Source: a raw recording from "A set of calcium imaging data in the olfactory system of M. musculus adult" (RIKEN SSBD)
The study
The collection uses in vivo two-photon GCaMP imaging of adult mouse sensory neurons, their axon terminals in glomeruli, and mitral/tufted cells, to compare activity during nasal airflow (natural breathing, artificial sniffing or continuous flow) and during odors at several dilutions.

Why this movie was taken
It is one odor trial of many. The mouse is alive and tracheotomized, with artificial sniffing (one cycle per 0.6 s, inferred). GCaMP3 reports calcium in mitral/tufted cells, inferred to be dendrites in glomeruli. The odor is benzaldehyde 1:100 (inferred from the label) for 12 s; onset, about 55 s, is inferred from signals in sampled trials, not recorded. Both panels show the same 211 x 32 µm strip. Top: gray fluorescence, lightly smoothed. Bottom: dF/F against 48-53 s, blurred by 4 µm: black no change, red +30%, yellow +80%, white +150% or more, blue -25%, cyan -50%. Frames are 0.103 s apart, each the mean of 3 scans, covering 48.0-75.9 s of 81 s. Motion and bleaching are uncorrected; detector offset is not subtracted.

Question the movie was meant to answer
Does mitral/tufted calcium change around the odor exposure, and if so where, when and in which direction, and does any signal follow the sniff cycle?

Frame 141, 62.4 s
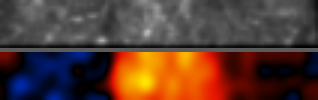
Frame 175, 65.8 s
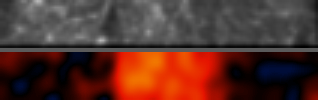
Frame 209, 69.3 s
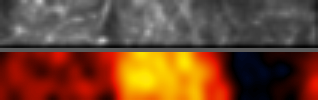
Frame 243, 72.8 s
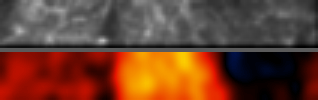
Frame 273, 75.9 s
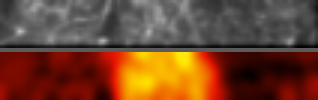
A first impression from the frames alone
Middle glomerulus changes from sniff-pulsed to a steady, raised state after a surge near odor end. Shown: dendritic calcium swings once per 0.6 s during odor, climbs without a trough from about 37% (67.1 s) to 84% (67.7 s), then holds near 58-73% to 75.9 s with no sniff swing above noise. The mesh tuft keeps beating, so airflow continues. Knowledge: GCaMP3 decay, about half a second in the far tuft here, cannot hold this level, so drive must persist. Inference: odor end may release sensory neurons from block or output cells from inhibition, after which recurrent tufted-cell excitation or tonic sensory firing holds the state. A change of temporal code within one glomerulus, from phasic to tonic, goes beyond a simple off-response. The earlier summary reports the same sequence in three repeat trials.

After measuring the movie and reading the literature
Glomerulus stays excited, nearly unpulsed, after odor ends
In 4 of 4 trials of one field, calcium in one cluster of mouse olfactory output-cell branches pulses with each artificial sniff during benzaldehyde, surges about 12 s after it begins, then stays about as high for at least 8 s with most of the pulsing gone, while a neighbouring cluster still pulses.

The causal tests could not be run: no blank, other odor duration, other dilution, valve record or sensory-terminal movie exists here. What follows is a repeatable description of one glomerulus in one field, with an inferred cause.

During benzaldehyde the middle territory's dendritic calcium rises and falls with each 0.6 s artificial sniff. In 4 of 4 trials a trough is skipped, calcium surges 12.0-12.1 s after the odor response begins, and then it stays high until the clip ends. As exposure lasts 12 s, odor end is the likely trigger. The surge relaxes over about 2.5 s, and after 70 s the level is flat.

Pulsing is strongly reduced but not abolished at once. The swing at 68-72 s retains 21-27% of its odor value in every trial. At 72-75.9 s it retains 2-7% in three trials and 22% in trial 16, none clearly above neighbouring frequencies. The left glomerulus swings at 0.10-0.14 after odor, above its 0.09-0.10 before, so sniffing continues. Its own swing shrinks during odor. Loss is seen pixel by pixel. Clipping, drift, motion and repeated frames do not explain it. The averaging of three scans keeps 95% of such a rhythm and is the same throughout; both display panels agree.

The reader's word 'raised' needs narrowing. The late mean exceeds the odor mean in 3 of 4 trials and equals it in trial 16; the plateau lies near the odor-phase peaks, with troughs filled. The glomerulus was also nearly unpulsed before odor, so fading pulses are unsurprising. Persistence is the interesting part.

The right tuft's calcium decays in 0.6-0.9 s, so continuing drive is inferred. The left glomerulus is suppressed during odor and goes above baseline afterwards, which fits release from inhibition. The tuft shows no such rebound, and its weak late return of pulses near 75 s in three trials also suits slow sensory recovery or lingering odor. Flatness argues against simple odor clearing but does not exclude it. A flow change is less likely. Recurrent tufted excitation is untested.

The nearest paper opened, PMC13066794, already describes persistent OFF activity in mouse mitral/tufted glomeruli; PMC8059884 shows coupled and tonic input in the same glomerulus for different odors. The remainder is one glomerulus moving from pulsed to sustained calcium within a trial. I did not find that in print, but the probable source paper was unavailable. I rate this a robust new case of a known kind.

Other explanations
1. Residual odor in mucus or tubing giving steady sensory drive, 0.27. FOR: strong dilution; tuft silent during odor and weakly pulsing again only near 75 s in trials 16, 17, 19; surge relaxes for ~2.5 s. AGAINST: flat slope after 70 s, where clearing predicts decline; but an insensitive or saturated stage could hide clearing. 
2. Valve or airflow change at odor end, mechanosensory, 0.08. FOR: left glomerulus mean and swing also rise by 67.5-68 s and end above pre-odor values. AGAINST: 0.6 s period unchanged, middle almost airflow-insensitive before odor. Not testable without blank or flow record. 
3. Phase cancellation between differently timed branches, 0.03: pixelwise swing also falls, 0.14-0.17 to 0.015-0.027; finer mixing than the blur is not excluded. 
4. Saturation, drift, motion, duplicates, display scaling, 0.02: checks speak against. Early odor cycles swing at means of 1.10-1.46. 
5. Spontaneous burst alone: contradicted by the 12 s timing in 4 of 4.

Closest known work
Nearest opened: PMC13066794 (passages): OFF responses in mouse mitral/tufted glomerular dendrites, odor identity decodable 10-15 s or longer after odor, release from inhibition proposed. Same: sustained post-odor dendritic calcium. Differs: ON and OFF ensembles nearly exclusive and anticorrelated, whereas one glomerulus here is active in both; no passage read treats loss of sniff pulsing. 
PMC8059884 (passages): glutamate onto these dendrites can be respiration-coupled for one odor and tonic for another in the same glomerulus; some rises return slowly after offset. Differs: not a change at odor end within a trial. 
PMC3578271 (passages): juxtaglomerular OFF cells, latency follows odor duration; transient, interneurons. 
PMC3610170 (passages): sniff-locked glomerular calcium; apparent offset responses from sniff bursts, which fixed artificial sniffing should exclude. 
PMC4254087 (passages): long spontaneous mitral bursts, respiration-entrained. 
PMC5719977 and PMC4672005 (word searches) and PMC8275716 (no match): nothing matching returned. 
PMC3761593 (Patterson 2013 afterimage): not openable. Matsumoto 2009 persistent discharge: citation only. 
LEFT AS NEW: the within-trial passage of one glomerulus from pulsed to nearly unpulsed, equally high calcium at odor end.

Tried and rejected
Rejected: clipping and duplicates, drift and motion, pixel-scale cancellation, gray-display scaling and choice of decay constant or window length. Processing: 3-scan averaging keeps 95% of a 0.6 s rhythm and is identical before and after, so it cannot create the change; blur could hide very fine branch differences; the clip ends at 75.9 s of 81 s, so the plateau's end is unseen. The null band of 2.3-4.5 Hz was too lenient and was replaced by neighbouring frequencies. Corrected: my first report said the left glomerulus pulses at 0.10-0.14 throughout; during odor it is only 0.026-0.056. Findings against the reading: trial 16 mean not raised and 22% residual; 21-27% early residual in all trials; surge partly relaxes; tuft does not rebound.

